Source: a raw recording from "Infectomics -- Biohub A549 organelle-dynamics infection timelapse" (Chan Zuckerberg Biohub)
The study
Live A549 human lung adenocarcinoma cells carrying fluorescent reporters are filmed on Mantis, a correlative label-free and light-sheet microscope, to follow organelles with and without virus. With this marker, 9 uninfected fields (well A1) and 45 dengue fields (MOI 5, five wells) were filmed.

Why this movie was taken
It is one uninfected control field, well A1, with no virus or vehicle added. Left: fluorescence, green = G3BP1 (cytosolic; gathers in stress granules), magenta = pAL40 (viral infection reporter; from general knowledge, such sensors are anchored in the endoplasmic reticulum and enter the nucleus once cut by the viral protease). Right: label-free phase of the same field, one plane. 67 frames, 30 min apart, from 5 h to 38 h after the other wells were infected (taking the archive's time as the first frame); 0.227 µm per pixel. Fluorescence is a projection that may not span the cells' whole depth, shown at fixed contrast with gamma 0.7; the brightest parts can saturate. Bleaching, drift and focus are uncorrected. Fields of one well can overlap.

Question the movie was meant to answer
Without virus, how do the distribution and brightness of G3BP1 and the reporter, and the cells' shape, number and movement, behave over these 33 h?

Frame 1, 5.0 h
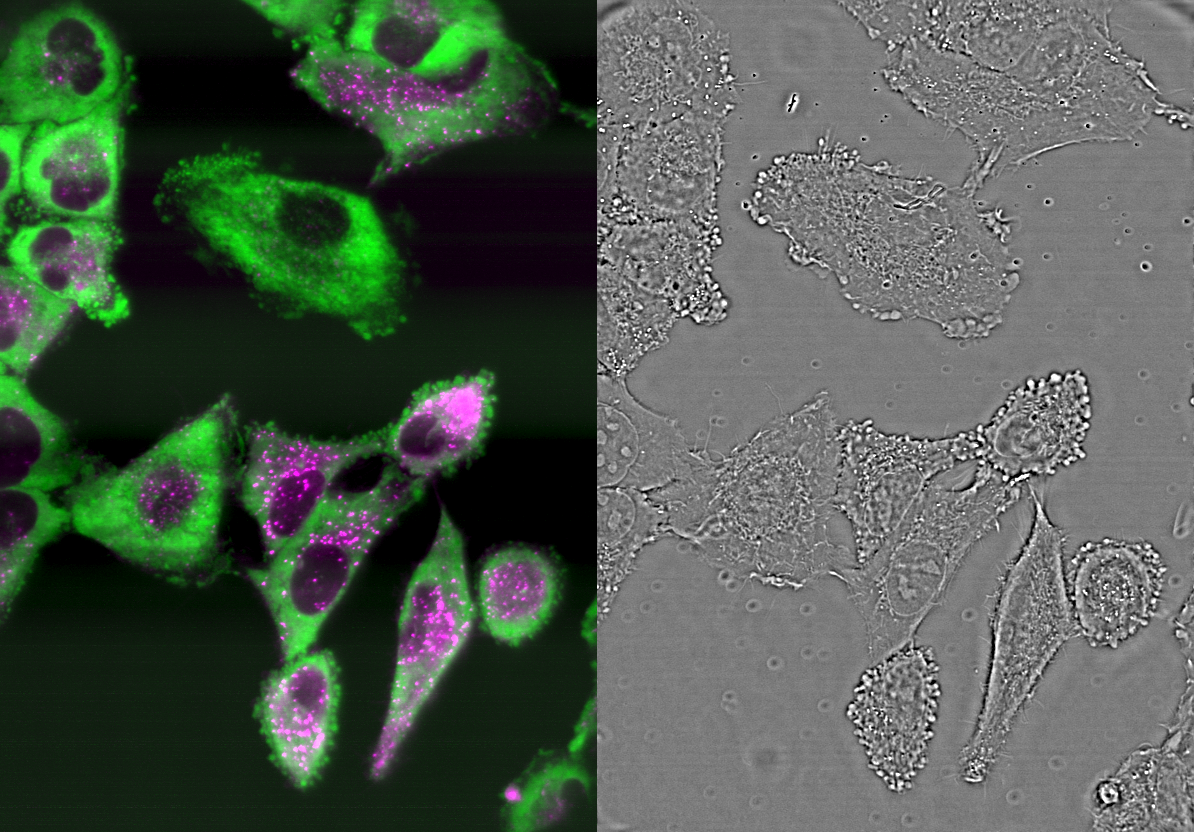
These A549 lung carcinoma cells carry two readouts of how a cell meets a virus. G3BP1 is an RNA-binding protein that normally stays dispersed in the cytosol. When translation initiation stalls, mRNA released from ribosomes drives it to condense into stress granules, and in other work flaviviruses often blunt this response. The pAL40 reporter, if it is the usual ER-anchored sensor, should stay outside the nucleus until viral protease cuts it. With no virus here, the field tests how much both signals change through growth, movement and culture stress alone.

At 5 h the cells look unstressed by the G3BP1 criterion: it fills the cytoplasm smoothly, leaves the nuclei dark, and forms no clear granules. The reporter varies widely between neighbours, probably from uneven expression, and is often punctate rather than a plain ER network; the puncta may be aggregates or lysosomal cargo. Those overlying nuclei could lie above or below them in the projection, so they do not establish cleavage.

The cells are subconfluent, ranging from broad and spread to spindle-shaped and compact. Many carry rounded, bleb-like protrusions that contain G3BP1 and also appear in phase, suggesting active cortex or incomplete spreading; one frame cannot separate these from early injury. Several left-hand cells have lobed or paired nuclear profiles.

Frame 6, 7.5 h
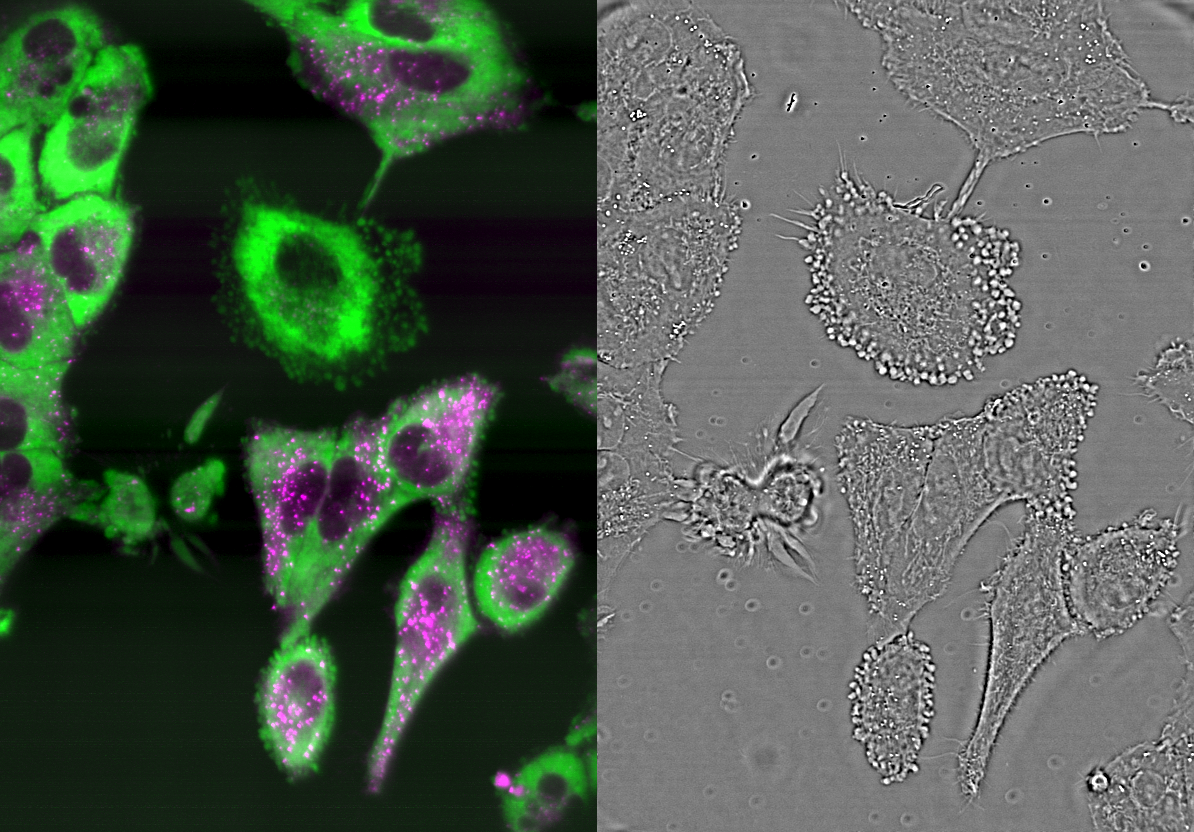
The triangular cell beside the left-hand group appears to enter mitosis and divide, so the uninfected culture is still proliferating. It stays spread with a clear nucleus through 6.5 h. By 7.0 h it has contracted and G3BP1 covers the former nuclear area, as expected once the nuclear envelope breaks down. By 7.5 h a narrow neck joins two lobes, most likely a cytokinetic furrow, with blade-like strips of cytoplasm still attached around them. Fragmentation by apoptosis is less likely; two daughters respreading would settle it. Their low G3BP1 signal may mean the rounded cell rose out of the imaged depth, not that protein was lost.

The large isolated cell repeatedly retracts and re-extends, its blebs and fine fibres changing sides, while G3BP1 concentrates around the nucleus, probably because the cell body thickens. This reversibility favours active cortical contraction over injury. Elsewhere, the compact cell spreads against its two neighbours. No clear stress granules form, and the reporter remains punctate without evident nuclear filling.

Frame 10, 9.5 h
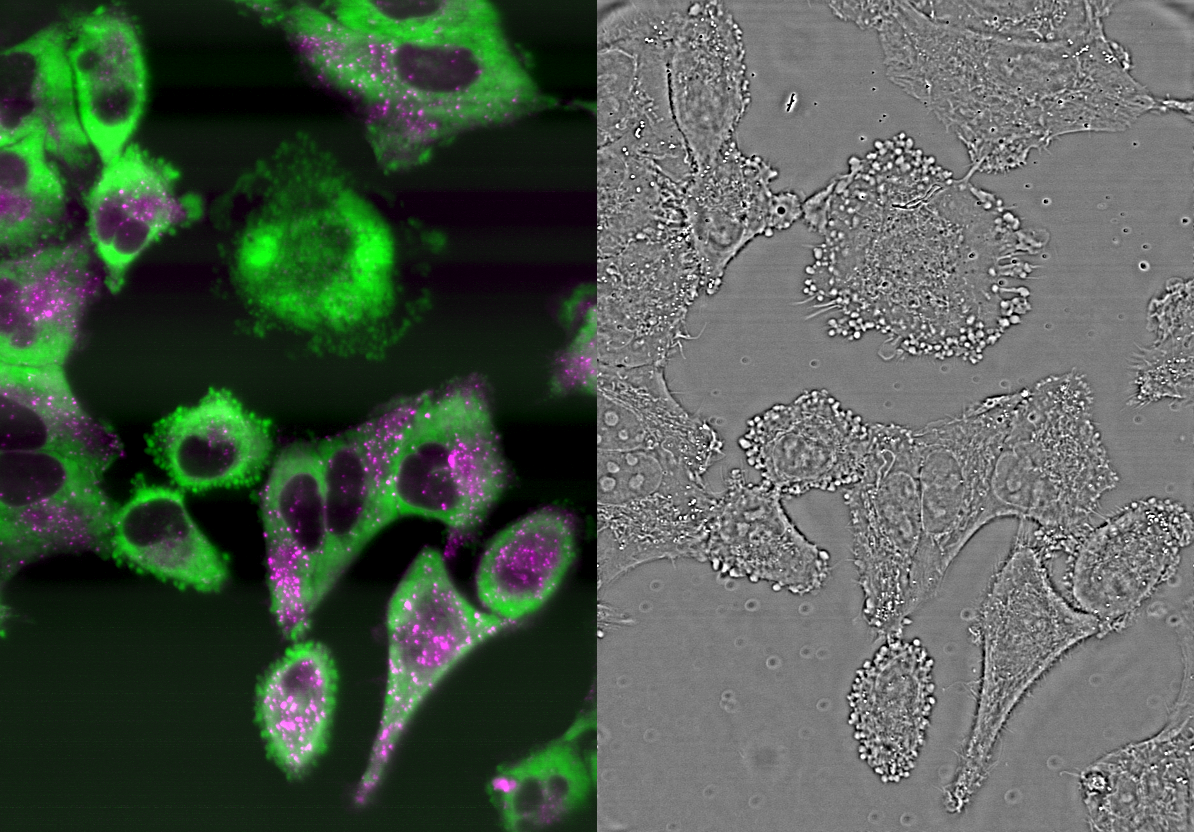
The contracted triangular cell has completed division, supporting cytokinesis over apoptosis. By 8.0 h its two lobes have become separate, respreading daughters, and by 8.5 h both have clear nuclei that exclude G3BP1, as expected once nuclear envelopes reseal. G3BP1 brightens within one frame, too fast for resynthesis, so its dimness at 7.5 h probably reflected the rounded cell's height. Neither daughter shows obvious nuclear reporter filling, so passage through mitosis did not mimic a cleavage signal here.

The large isolated cell keeps blebbing and shifting its protrusions. At 9.5 h its dark nuclear area fades beneath diffuse G3BP1, with brighter cytoplasm to either side. This could be early nuclear envelope breakdown, but the cell remains spread, so cytoplasm overlying the nucleus is equally plausible. Those broad patches are too large and diffuse for typical stress granules.

One left-hand cell with a lobed nucleus narrows and extends a blebbing edge toward the large cell, while the spindle-shaped cell withdraws its upper end from the cluster: ordinary motility and contact remodelling.

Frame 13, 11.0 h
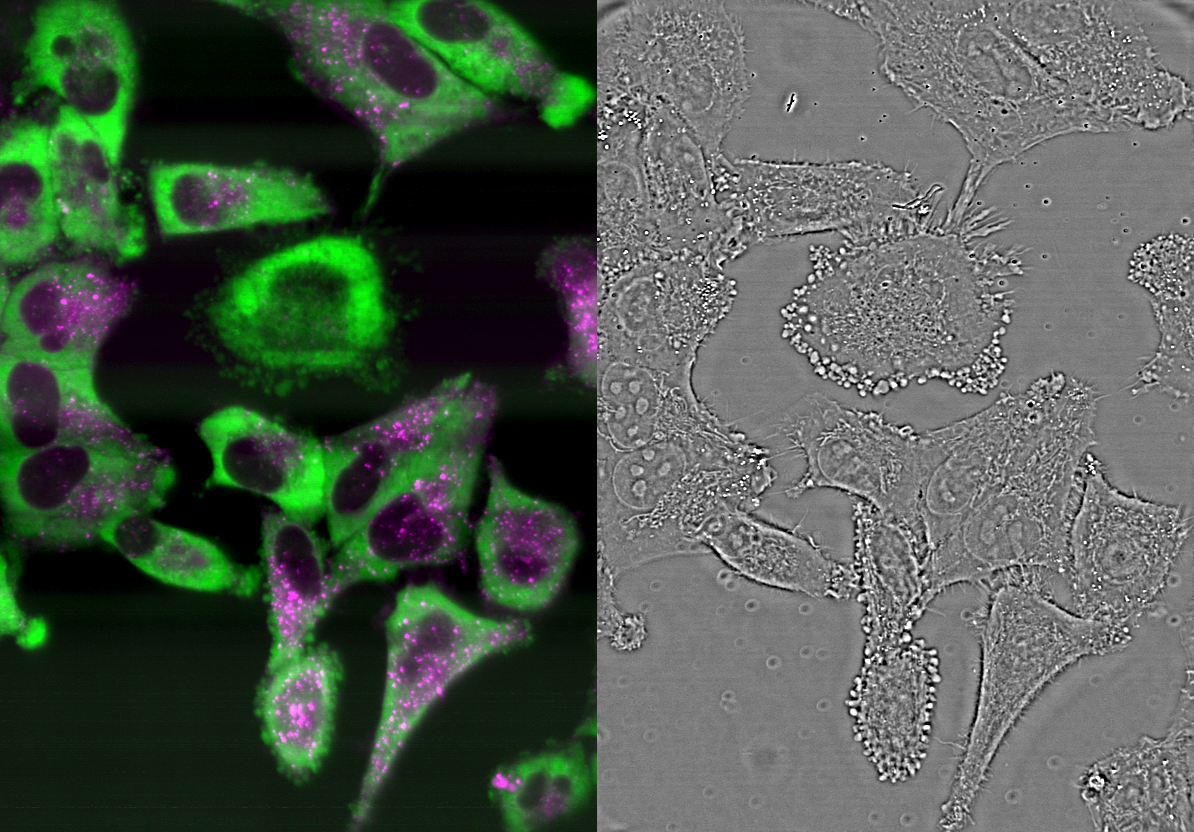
The uninfected cells are crawling and rearranging their contacts rather than showing a stress response. The left-hand cell with the lobed nucleus leaves its cluster, meets the large isolated cell by 10.0 h and is elongated by 10.5 h. The large cell then shows straight retraction fibres toward the newcomer, while blebs crowd its opposite side, and by 11.0 h the fibres lie along its upper edge. This fits contact-triggered protrusion switching, though this cell also repolarised before contact. Its dark nuclear area reappears at 10.0–10.5 h and partly fades again at 11.0 h without rounding, so overlying cytoplasm now explains the 9.5 h view better than mitotic entry.

The two small cells that appear to be the recent daughters lose most of their blebs: the upper spreads smoothly by 10.5 h and the lower elongates by 11.0 h, probably as adhesion replaces bleb-dominated protrusion. G3BP1 remains diffuse without clear stress granules, and reporter puncta show no convincing nuclear filling.

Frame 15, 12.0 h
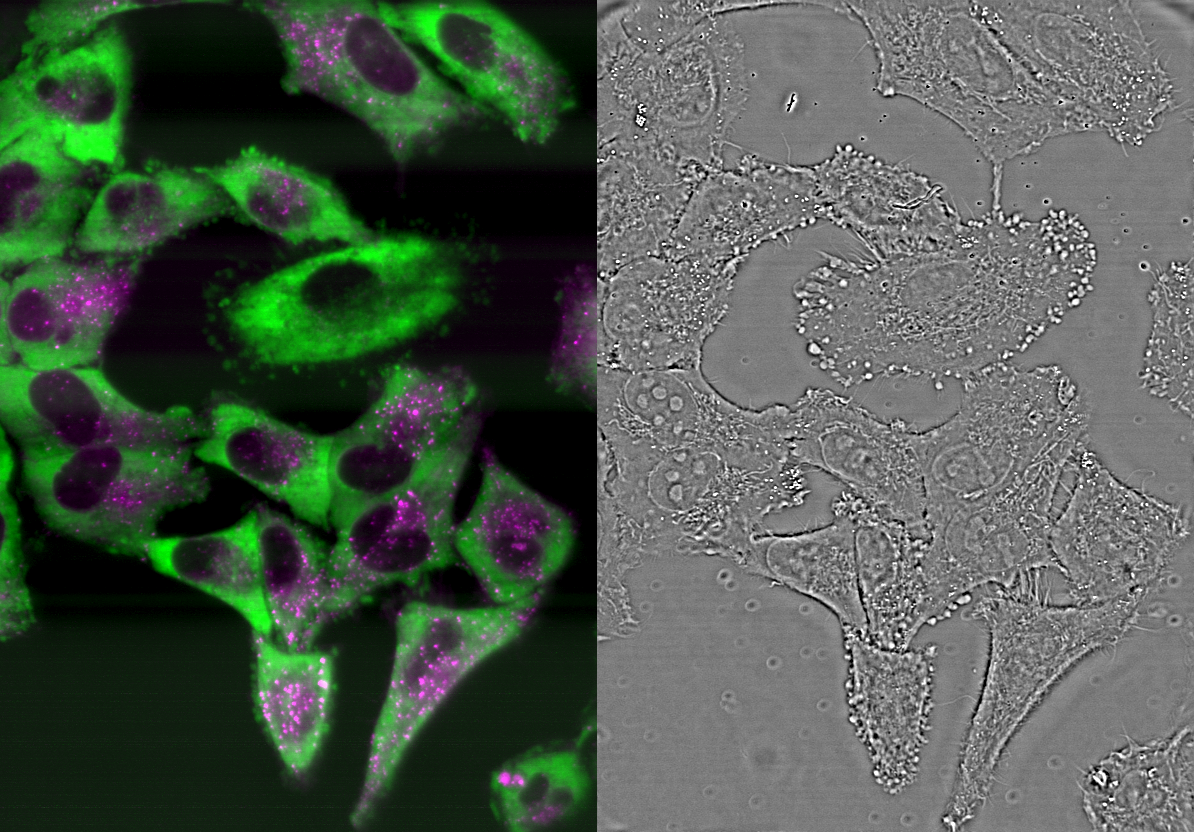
The uninfected cells keep closing gaps and building contacts, with no sign of stress. The lower presumed daughter, elongated at 11.0 h, spreads by 11.5 h into a wedge along its narrow neighbour, and the straight boundary between them persists at 12.0 h. The upper one extends toward the left-hand group. The newcomer advances beside the large cell, and another left-hand cell elongates behind it. Contact may guide this, but simple following into open space would look the same.

The large cell stretches away from the newcomer: blebs now crowd its far end, while retraction fibres mark the side left behind. Its nucleus is clear again, further weakening mitotic entry. Blebbing is quickly reversible elsewhere too, as the small lowest cell is nearly smooth at 11.5 h and blebbing again at 12.0 h, favouring shifting cortical tension over injury.

The bright G3BP1 bulb on one upper cell resolves by 12.0 h as that edge respreads, so it was probably thick cytoplasm. No clear granules form, and reporter puncta show no evident nuclear filling.

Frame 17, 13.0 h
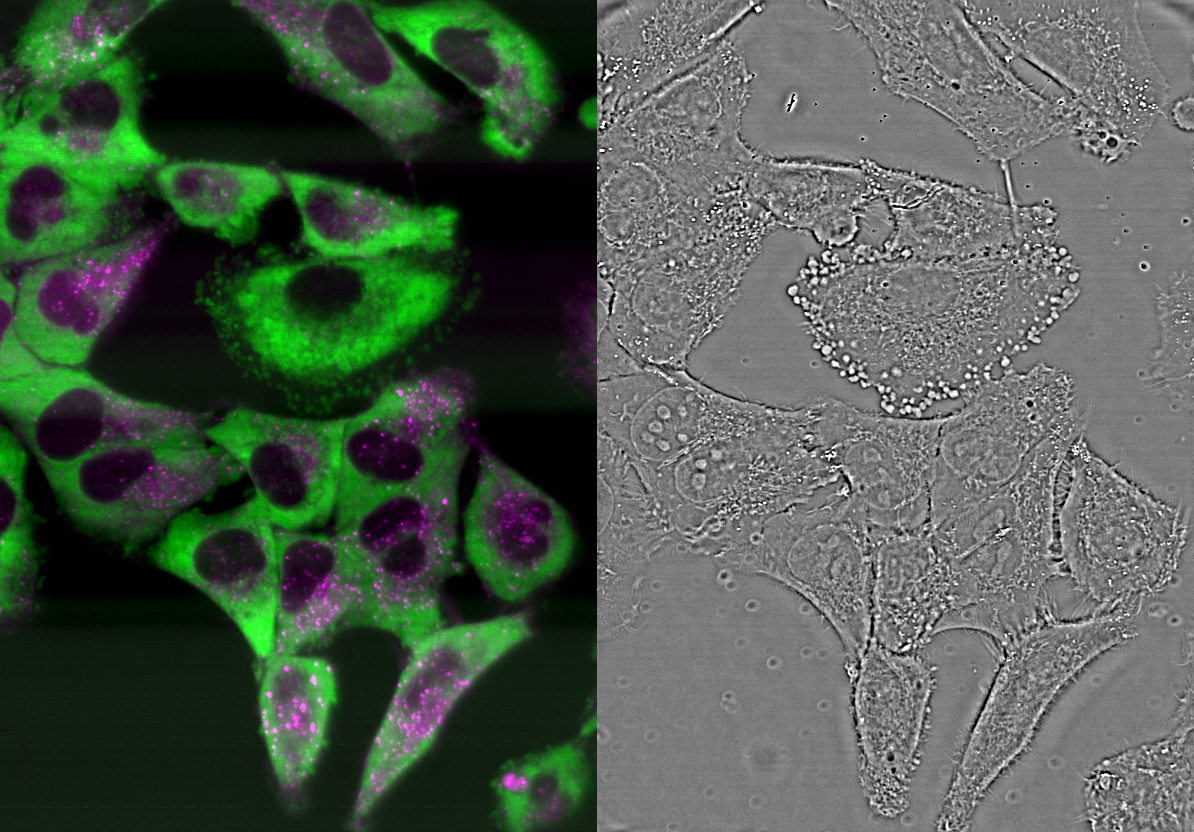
The newcomer and the large cell are settling into a shared boundary while the large cell turns its protrusive side away. The newcomer first contracts, blebbing around its whole margin at 12.5 h, then by 13.0 h stretches smoothly along the large cell. Blebs now crowd the large cell's opposite, lower margin, the retraction fibres have gone and its nucleus lies near the contact. This strengthens contact-guided repolarisation, probably through local changes in Rho/Rac signalling, although the cell also switched sides when alone.

The follower elongates toward the newcomer, then shortens and blebs into the remaining gap. A reporter-rich left-hand cell extends a tapered process toward it, puncta lining the process, consistent with vesicular cargo. The two presumed daughters broaden, closing much of the lower gap. The lowest cell again blebs strongly and smooths within 30 min.

G3BP1 is finely mottled in the large cell without discrete granules, so thin, organelle-filled cytoplasm is likelier than stress. Reporter still shows no convincing nuclear filling.

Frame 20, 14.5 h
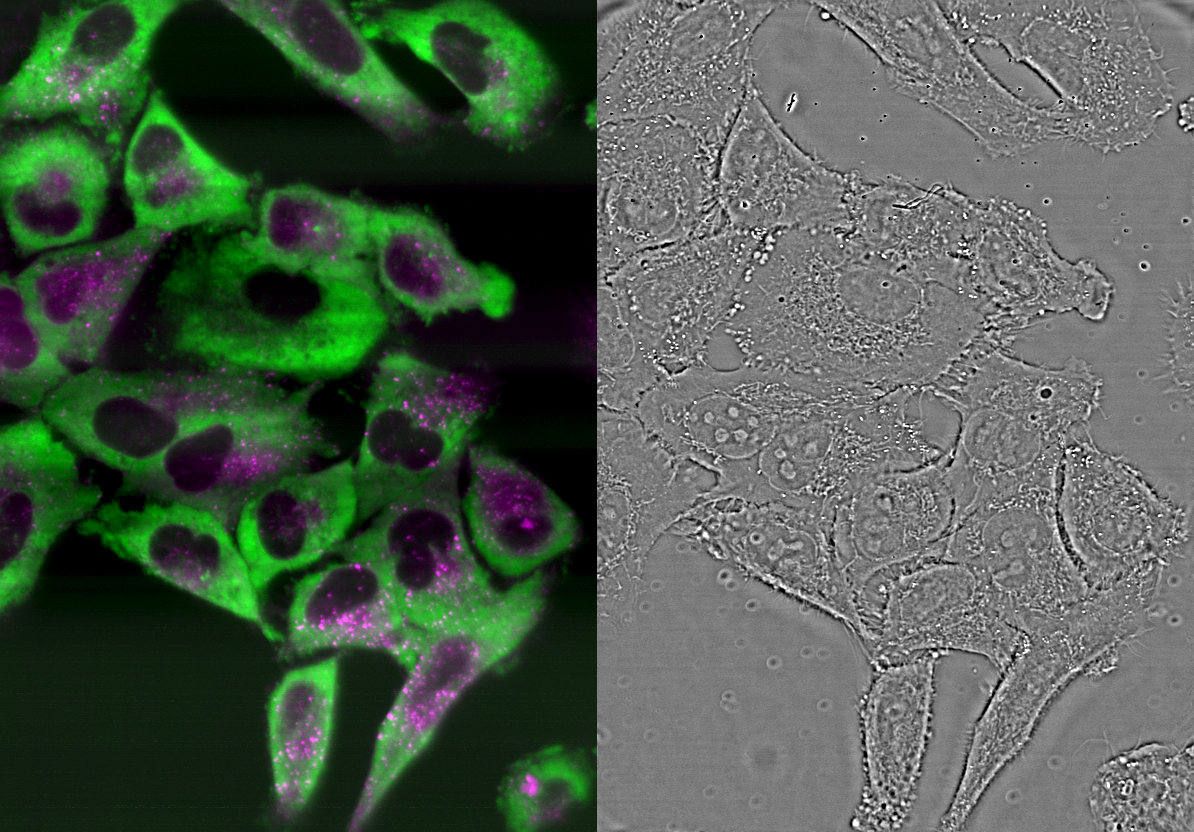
The large cell shifts from blebbing to smooth spreading as its neighbours close in. Its newcomer-side margin smooths first, by 13.5 h; blebs persist on the left and lower margins at 14.0 h, and only a short row remains beside the left-hand cells at 14.5 h. There G3BP1 fills a dim, broad sheet, probably thin cytoplasm. Adhesion and contact probably replace bleb-driven protrusion, but earlier reversals mean this may not last.

The newcomer slides past it behind a G3BP1-rich bulb that phase shows as a protrusion, so thick cytoplasm is likelier than a granule; the follower joins behind. The thin tether to the upper cell, still present at 14.0 h, has gone. Below, two closely apposed nuclei advance together into the gap; reporter puncta crowd the cytoplasm beside only one of them, so they may belong to two cells. The presumed upper daughter compacts and the lower blebs leftward.

No clear stress granules form. Reporter over the right-hand cell's nucleus becomes more diffuse with one bright spot, but overlying signal could explain this: a useful uninfected baseline.

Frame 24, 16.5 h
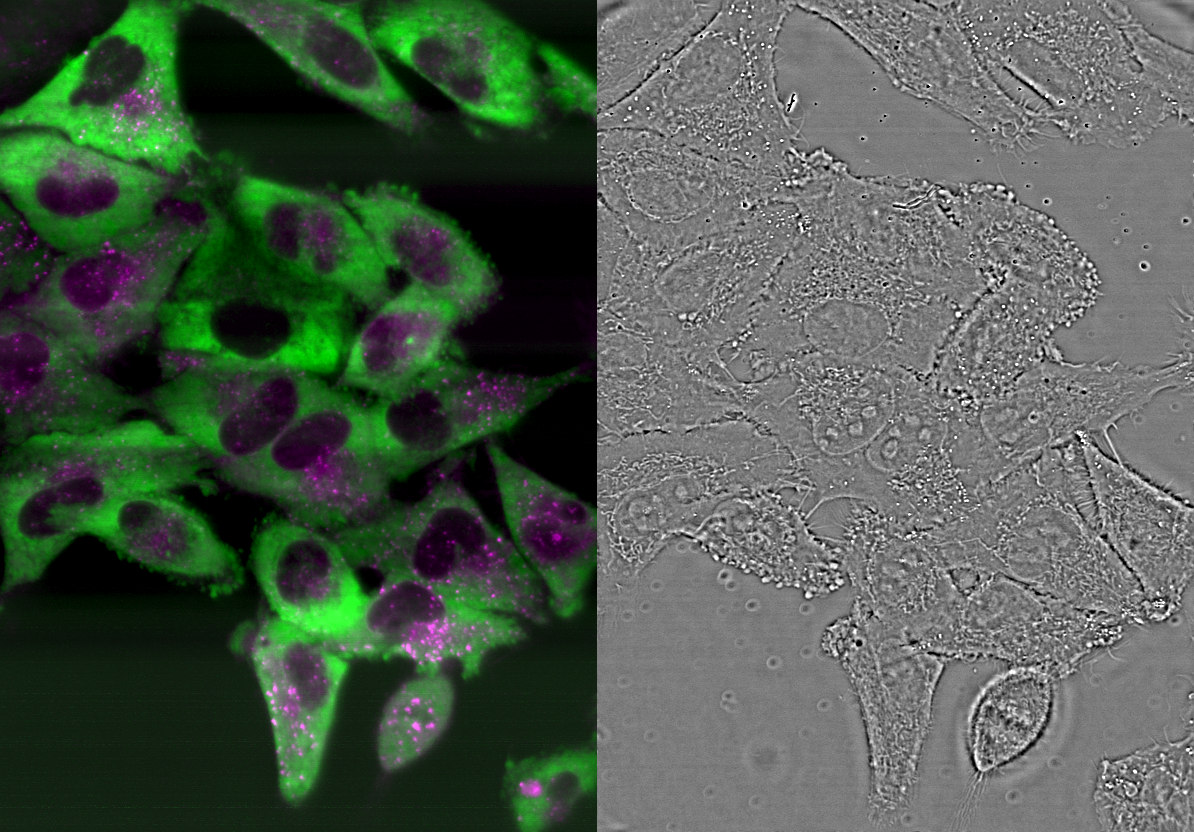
The uninfected culture probably enters another mitosis while its cells pack together. The reporter-rich spindle-shaped cell stays stretched through 16.0 h. By 16.5 h it has contracted into an oval with a strong phase halo, leaving fine retraction fibres at one end. G3BP1 now covers its former nuclear area and reporter has gathered into coarse clumps. Adhesion disassembly and envelope breakdown at mitotic entry would explain this, but no spindle or chromosome plate is clear; detachment or early death remains possible until it divides or respreads.

The follower narrows into a wedge, then slides down between the newcomer and the large cell; one small G3BP1-bright spot stands out in it at 16.5 h, and a lone aggregate is likelier than a stress response. The upper-left cell that has become triangular takes its former place, keeping the small round G3BP1-free body that has sat beside its nucleus since at least 11 h. Boxed in, the large cell narrows and stays smooth along its contacts, but by 16.5 h blebs reappear at the edge facing open space, supporting contact-linked smoothing. The paired nuclei below travel together, yet reporter puncta crowd the cytoplasm beside only one, so two apposed cells are at least as likely as one binucleate cell.

Elsewhere G3BP1 remains diffuse, without convincing nuclear reporter filling.

